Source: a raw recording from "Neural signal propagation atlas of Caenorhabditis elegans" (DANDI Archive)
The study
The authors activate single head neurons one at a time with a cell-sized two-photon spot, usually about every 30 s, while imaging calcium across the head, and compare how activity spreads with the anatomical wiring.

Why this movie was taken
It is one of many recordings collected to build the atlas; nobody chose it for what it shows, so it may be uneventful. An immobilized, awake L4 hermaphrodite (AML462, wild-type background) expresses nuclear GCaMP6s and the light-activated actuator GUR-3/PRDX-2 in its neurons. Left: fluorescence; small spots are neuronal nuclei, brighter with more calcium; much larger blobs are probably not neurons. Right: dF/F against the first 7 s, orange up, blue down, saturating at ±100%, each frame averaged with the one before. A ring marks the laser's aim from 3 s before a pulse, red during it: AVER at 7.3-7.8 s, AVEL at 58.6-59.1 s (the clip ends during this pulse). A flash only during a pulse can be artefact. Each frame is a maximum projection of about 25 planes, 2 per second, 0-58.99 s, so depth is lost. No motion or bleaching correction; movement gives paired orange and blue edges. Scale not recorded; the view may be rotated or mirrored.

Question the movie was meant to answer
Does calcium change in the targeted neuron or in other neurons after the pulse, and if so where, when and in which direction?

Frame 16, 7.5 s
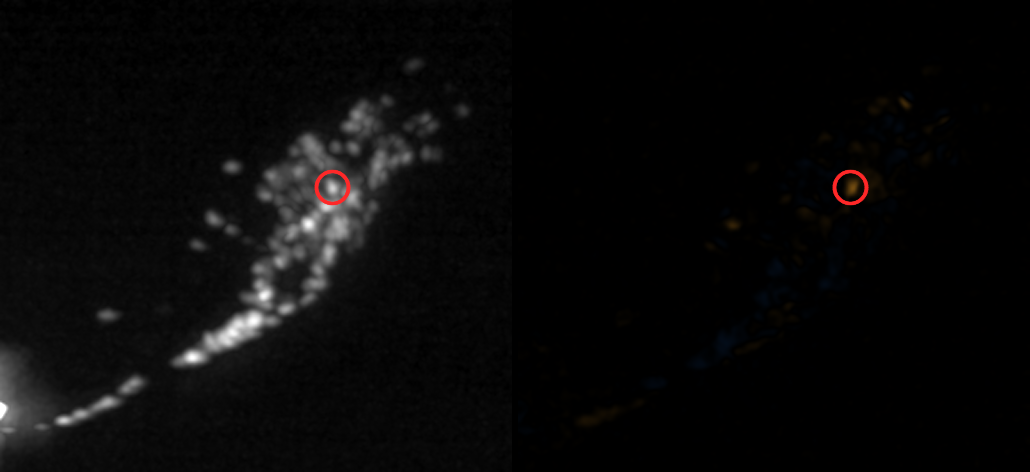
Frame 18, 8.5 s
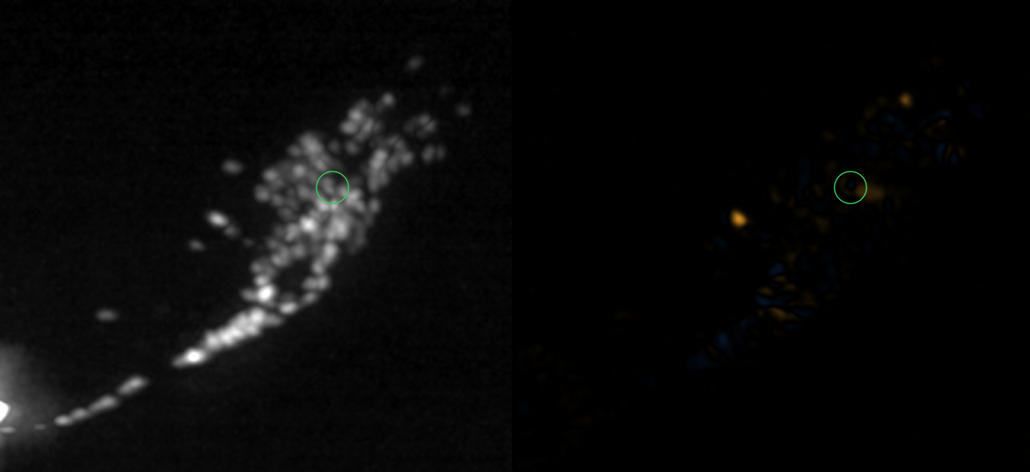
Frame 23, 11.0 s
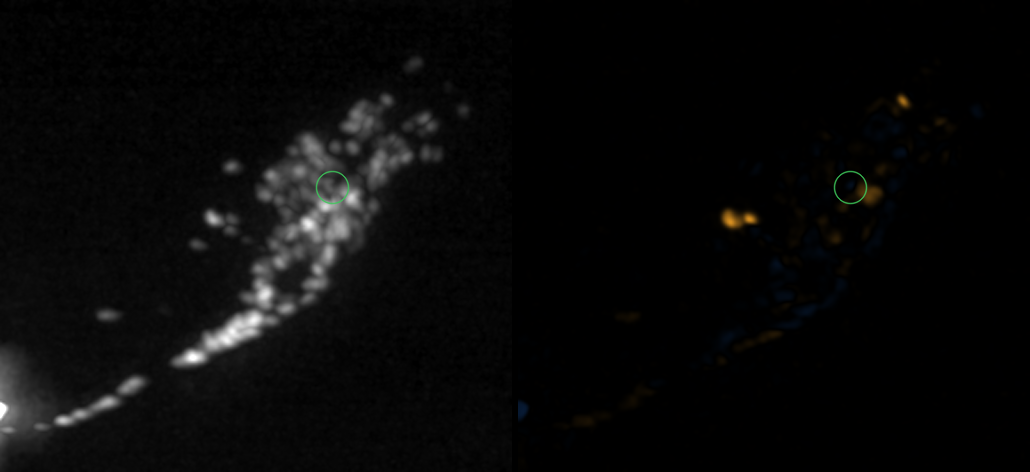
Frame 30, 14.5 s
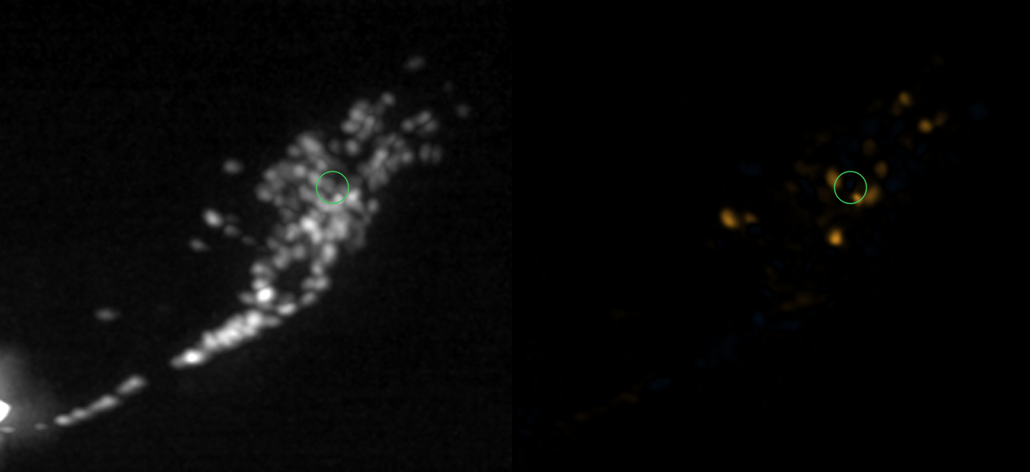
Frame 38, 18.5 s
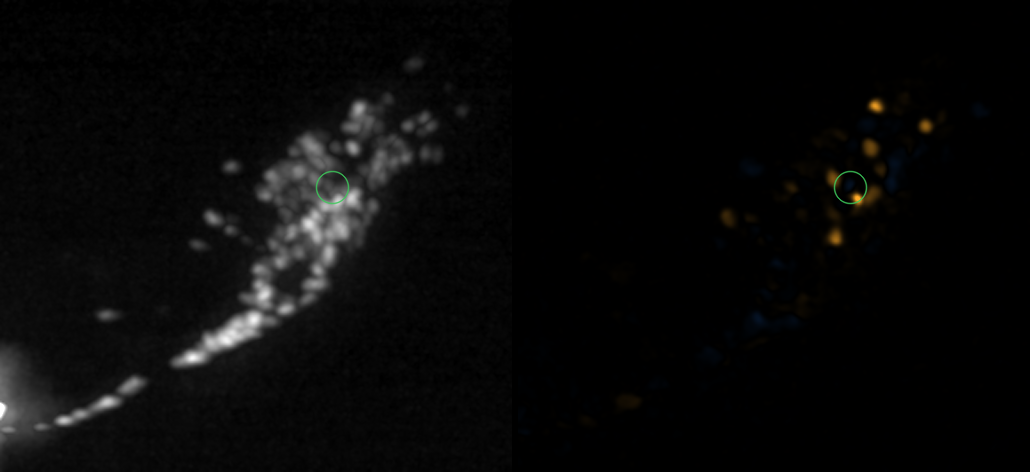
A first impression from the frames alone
Two distant neurons become active together twice, the second time without a pulse. Both nuclei are bright at about 8.5-15 s, both are near rest in the middle of the movie, and both are bright again from about 53 s to the end. The outer-end neuron leads in the second episode (from about 40 s) and the anterior nucleus joins later (from about 48 s). They sit at opposite ends of the imaged ganglia, so local light or scatter cannot link them. Inference: they share an input, coupling or brain-wide state, and the post-pulse response may be one instance of a spontaneous pattern. Only two episodes are seen.

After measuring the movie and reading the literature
Two far-apart worm neurons rise together twice
In one immobilized worm, two widely separated nerve cells brightened together twice, once around a laser pulse and once with no recent pulse, so the first rise cannot simply be read as a response to the laser.

What cannot be tested comes first: the cells' names, whether the pair recurs outside this minute, and whether it occurs without stimulation.

What is seen is narrow and solid. Of 64 segmented nuclei, 2 are high at 9-13 s, near rest in mid-movie and high again at the end. One is isolated behind the ganglia, the other near the front of the head; magnified frames show the same nuclei each time. Their traces correlate at 0.89, the highest of 1740 distant pairs, with p=0.004 after allowing for that choice, and the link survives removal of the main population components. It lies wholly in the two slow rises: fine fluctuations between them do not correlate (0.07). The outer cell begins the second rise about 5 s earlier, but cross-correlation shows no lead.

Was the first episode caused by the laser? The anterior nucleus is already raised at 6.5-7.0 s, before the pulse at 7.3 s, beyond anything in its quiet periods. The outer nucleus is not, and the steepest rise follows the pulse. The ring-centre region flashes for one frame and shows no lasting response, so the paper's inclusion rule, which needs an autoresponse, might have dropped this pulse. An onset before the pulse is an even bet.

The raw data handling is unlikely to have made this. The left panel has no frame averaging; smoothing is over 3 planes; depth projection loses identity but cannot raise two distant nuclei for 6 s or more. The excerpt does limit it: one minute, two episodes, the second cut off by a new pulse.

Each episode also contains a large neck twitch, about 44 s apart. A smaller shift before the first is not significant. The interval recalls the defecation cycle, but two events make no rhythm, and no AVL-like spike or gut signal was found.

Elsewhere, the same kind of unpulsed second rise appears in 1 of 5 other movies (2 of 5 post-pulse cells in worm 83), and strongly correlated distant pairs in 4 of 5.

I conclude that a shared slow spontaneous drive is likeliest; its cause is untested. The nearest paper opened, on AVL and DVB, already shows distant neurons firing together repeatedly. What remains new is one unnamed pair in one worm, useful mainly as a warning that spontaneous events can overlap stimulation pulses.

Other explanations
1. Episode 1 evoked by the pulse, episode 2 separate (about 25%). For: steepest rise 0.7-1.2 s after pulse onset; outer cell not significantly early. Against: anterior cell early; no sustained response in the ring-centre ROI (though AVER could lie beside it: a nucleus just right of the ring does rise); repeat without a pulse.
2. Chance overlap of two slow signals (about 10%). For: 2 episodes, chosen after viewing; no fine correlation; 4 of 5 other movies have r>0.8 distant pairs. Against: p=0.004 with selection over 1740 pairs. That null assumes stationary traces, which two long rises do not satisfy.
3. Motion, focus or projection artefact (about 5%). For: each episode contains a twitch. Against: twitches last 0.5-1.5 s and brightness 6 s or more; every frame is a depth maximum; nuclei keep their shape and neighbours do not follow.
4. Different nucleus, same pixel (under 5%): constellations match, but depth is lost and cannot be excluded fully.
5. Light-sensing pharyngeal cells (about 5%). For: M1, I2, I4 and MI light or gur-3 data, position. Against: no light event before 53 s.
6. Global state of most cells: not supported; correlation with the first PC of the others is -0.60 and -0.30 and the partial r stays 0.90.
The percentages for accounts of the shared rise are rough judgements, not computed.

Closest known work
Nearest: PMC9120479 (opened in passages). AVL and DVB, far apart, fire synchronously every ~45 s, also in immobilized worms, with body contraction. Same: distant synchronous neurons, recurrence, contraction. Differs: brief spikes, one cell in the tail, rhythm shown over many cycles.
PMC10632145 (opened in passages): same dataset; treats response variability and spontaneous correlations in aggregate, not this pair.
PMC10349088 (opened in passages): AVL and hmc active about every 50 s with neck contraction; hmc is not a neuron.
PMC8331187 (opened in passages): light-driven M1 with I2/I4; needs light.
PMC4657007 (abstract only): locomotion coupled to the defecation program.
Left as new: only that two unnamed head nuclei of one worm co-activate once around a pulse and once without.

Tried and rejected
Claim that both cells and the neck moved before the pulse: narrowed to the anterior cell alone. Claim of a clear outer-cell lead: narrowed to the early slope, as the cross-correlation does not show it. Defecation link: lowered; no AVL-like transient at both twitches in 64 nuclei and no blob intensity wave, a weak negative with nuclear GCaMP at 2 Hz. A neighbour at x230,y218 joined only episode 1, so the whole pattern does not replay. Cell naming by position: not possible; URX/AQR search gave nothing usable. Optical flow was noisy near brightening nuclei; a blurred reference flagged motion only in the anterior neck window. No duplicate frames. A check segmented 60 nuclei and a check 64, from slightly different thresholds. The worm 52 raw-pair test in a check was invalid (undefined traces).

